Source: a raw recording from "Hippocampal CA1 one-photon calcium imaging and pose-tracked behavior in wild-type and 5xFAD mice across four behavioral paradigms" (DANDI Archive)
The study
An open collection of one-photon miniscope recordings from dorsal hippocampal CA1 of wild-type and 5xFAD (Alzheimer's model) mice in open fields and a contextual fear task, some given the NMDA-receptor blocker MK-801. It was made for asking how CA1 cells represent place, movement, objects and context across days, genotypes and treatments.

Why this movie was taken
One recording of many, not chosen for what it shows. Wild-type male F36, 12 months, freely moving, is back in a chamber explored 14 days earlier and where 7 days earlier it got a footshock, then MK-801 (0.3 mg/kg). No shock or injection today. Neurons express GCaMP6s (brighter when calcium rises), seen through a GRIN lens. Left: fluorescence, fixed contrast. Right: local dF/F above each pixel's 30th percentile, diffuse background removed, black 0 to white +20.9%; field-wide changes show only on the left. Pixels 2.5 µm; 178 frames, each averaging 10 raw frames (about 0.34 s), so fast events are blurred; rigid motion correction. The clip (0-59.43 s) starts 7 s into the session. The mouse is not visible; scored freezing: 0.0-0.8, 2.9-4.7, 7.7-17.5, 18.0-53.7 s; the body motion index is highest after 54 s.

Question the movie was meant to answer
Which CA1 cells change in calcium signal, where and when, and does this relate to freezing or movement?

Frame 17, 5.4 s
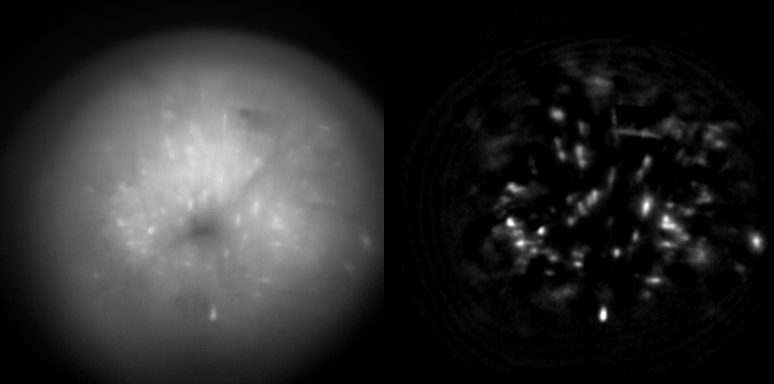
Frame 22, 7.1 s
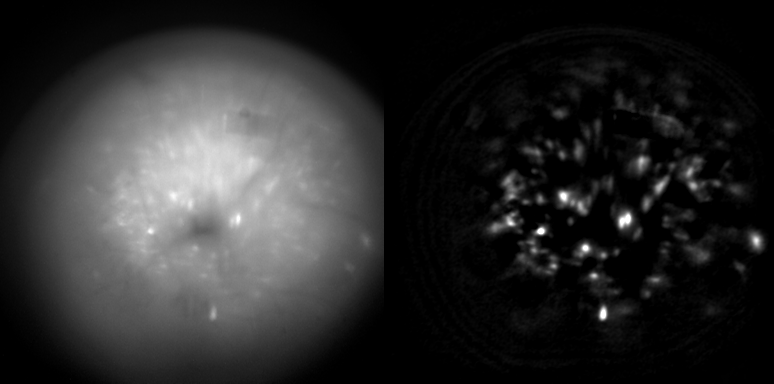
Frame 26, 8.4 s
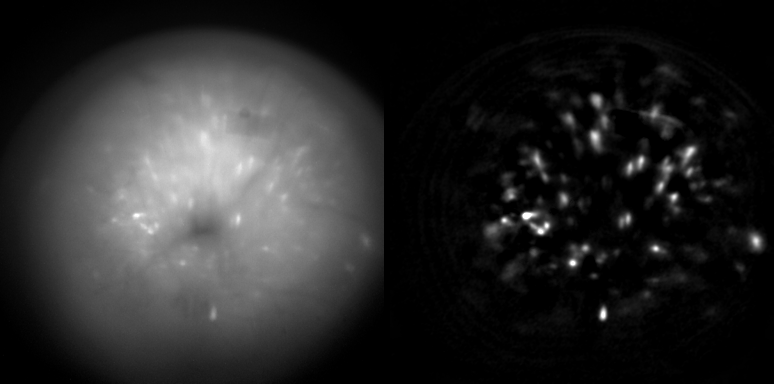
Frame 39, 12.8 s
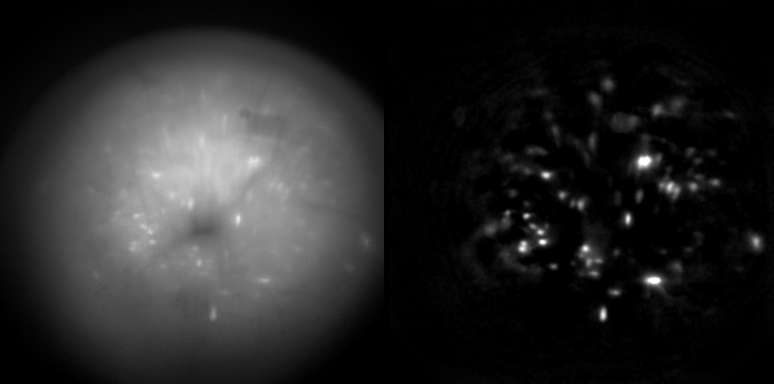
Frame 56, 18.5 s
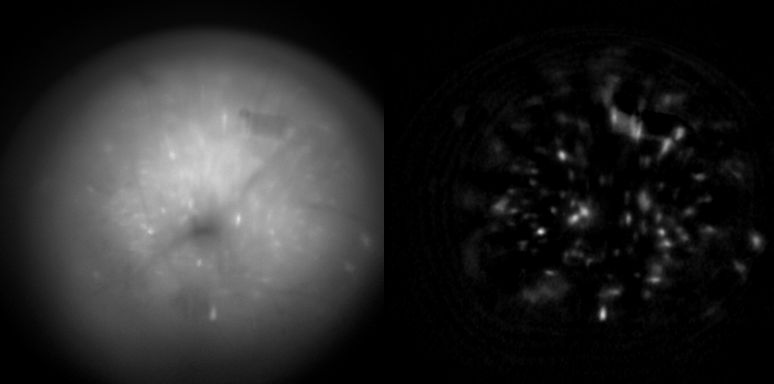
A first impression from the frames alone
The same lateral group seems to light up after freezing ends, on several occasions. Seen: sources in this patch jump at 5.4 s (0.7 s after freezing ends at 4.7 s), are up at 18.5-19.1 s (after the break starting at 17.5 s), and surge at 54.1 s (0.4 s after 53.7 s). A weaker source in the patch is lit at 2.4 s, after the first exit at 0.8 s. The notes treat each as a single transition. Inference: a local ensemble may be recruited at movement initiation or release from freezing. Against strict locking, weak rises precede 53.7 s, some lateral cells jump at the 7.7 s freeze onset, and part of the patch is lit at 20-22 s.

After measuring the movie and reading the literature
Hippocampal patch is not tied to freezing's end
A patch of mouse hippocampal cells that seemed to light up each time freezing ended in fact mostly began to brighten before the end of freezing or brightened within it, with largely different cells each time; why it brightens was not settled.

The first reader saw sources to the right of the central vessel light up after freezing ended, on several occasions, and suggested a local ensemble recruited at release from freezing.

The brightness is real. At the named times the patch is two to three times brighter than the other sources, in cell-sized spots, and the signal survives local background subtraction in the left panel. Patch shifts are about half a pixel or less, so brain motion is an unlikely main cause; focus was not tested directly.

The claimed meaning does not hold. Two of three rises are well under way before freezing ends, the third peaks after freezing has resumed, and two further peaks fall deep inside the long freeze. Onsets around exits do not clearly exceed shifted data (p 0.07-0.13), and onsets just after freezing begins do (p=0.02). One of 22 patch sources rises at all three exits, and exit patterns correlate only 0.13-0.20. In 0 of 3 other movies with scored freezing is there an excess of exit-locked cells. One result points mildly the other way: across the main field, 23 of 174 sources pass an exit test where 8.7 are expected, but they are not clustered.

What then drives the patch is not settled. Neighbouring sources are more synchronous in the long freeze than chance allows, even after a search over patches, though one-photon light from nearby tissue could add to this. The patch is also brighter in 2 s bins with more body motion, including small movements inside scored freezing (rho=0.72). But the whole field does this too. A link special to the patch fails: p=0.17-0.20 allowing for the choice of patch, 0.35 (p=0.11) with field brightness removed, and only 9 of 22 patch sources exceed r=0.5, against 22 of 152 others. The cell-movement link is absent in 4 of 4 other chamber movies, and the field link holds in 1 of 4. In the same mouse's open-field movie, with the field of view matched, the patch ignores speed while other cells follow it.

I therefore infer, at about 0.45, that the patch shares this clip's general coupling of fluorescence to movement, with some local co-activity; chance overlap of local events is a serious rival (0.3).

CA1 cells that follow small movements in immobility are published (PMC13400744), and two-photon work names bleed-through as a possible source of local clusters (PMC12933062). The dataset paper was not found. Averaging blurs timing by only 0.34 s, but a 59 s excerpt with three usable exits could produce the apparent link by chance. The full session with frame-rate motion would decide.

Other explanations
1. Ensemble for freezing exit or movement start (first reader), about 0.07. For: onsets around exits are 1.7-2 times the shifted mean. Against: p 0.07-0.13, larger ratio at entries, two of three rises precede exits, 1 of 22 cells recurs at all three, 0 of 3 other movies.
2. Local co-active events overlapping three transitions by chance, no movement relation, about 0.3. For: patch synchrony in the long freeze exceeds chance (variance 0.209 vs null max 0.105), also against a maximum over patches (4.92 vs 95% 2.57; without the 19 s event 3.94 vs 2.83), while the patch-specific movement link fails correction. Against: bright bins coincide with motion bumps.
3. Shared neuropil or out-of-focus light making neighbours look co-active, about 0.1 as the main cause and likely contributing to the others. For: nearest patch pairs r=0.37 (5 pairs); raw patch brightness rises with the field. Against: discrete spots, and different subsets at 27.8 and 32.9 s.
4. Brain motion or focus, about 0.08. For: gradient-fit residual dy in the patch correlates 0.61 with its signal (confounded by brightness change). Against: phase-correlation shifts of the patch about 0.5 px or less; the vessel region's fitted contrast changes little (0.03-0.10 at events in 3.7-54 s). Defocus was not tested directly.
5. Ripple-related reactivation: not testable at 0.34 s without LFP.

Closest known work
Nearest: PMC13400744 (opened in passages). In awake immobility 81 of 166 CA1 place cells raise firing with small whisker-pad movements. Same: some CA1 cells follow small movements while the animal is still. Differs: head-fixed, electrophysiology, no fear; no clustering along the radial axis. Left as new: nothing established; only a possible local grouping during fear recall.
PMC12933062 (opened in passages): two-photon imaging finds no clustering of CA1 place fields and names bleed-through as a possible cause of earlier local correlations.
PMC13309282 (opened in passages): dorsal CA1 ensembles tagged in freezing or no freezing at fear learning; cites CA1 cells active during or outside freezing. Not exits at recall.
PMC9640218 (opened in passages): CA1 assemblies selective for ripple patterns, with no anatomical bias. No freezing test seen in the passages.
PMC12517686 (not opened, abstract): synchronous CA1 ensembles in immobility and locomotion.

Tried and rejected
Exit and entry onset counts with circular shifts: no clear exit effect. Same-cell test: not the same set; the method finds repeats elsewhere (r up to 0.83), so it can detect recurrence. Exit locking in three other freezing movies: 6 of 105, 3 of 100 and 3 of 45 cells at p<=0.05 (expected 5.2, 5.0, 2.2); F31 traces are jumpy, so weak there. Main movie: 23 of 174 vs 8.7 expected from three exits, which counts mildly for exit locking somewhere in the field, but not spatially clustered (p=0.85); field step at exits +3.6%, p=0.02.
Patch as a special movement patch: p=0.17 and 0.20 after search correction; rejected as established. Patch as a fixed movement zone: no relation in open field. Quiet-pixel control fell (-0.63), as a high-pass filter gives near brightening cells, so uninformative.
Could processing have made it? Rolling background subtraction and the 30th-percentile baseline cannot by themselves place rises at exits, and the patch is seen in the left panel with a local annulus, but that too is processed. Averaging 10 raw frames blurs timing by about 0.34 s, less than the pre-exit leads. A 59 s excerpt with three usable exits can produce an apparent link by chance.

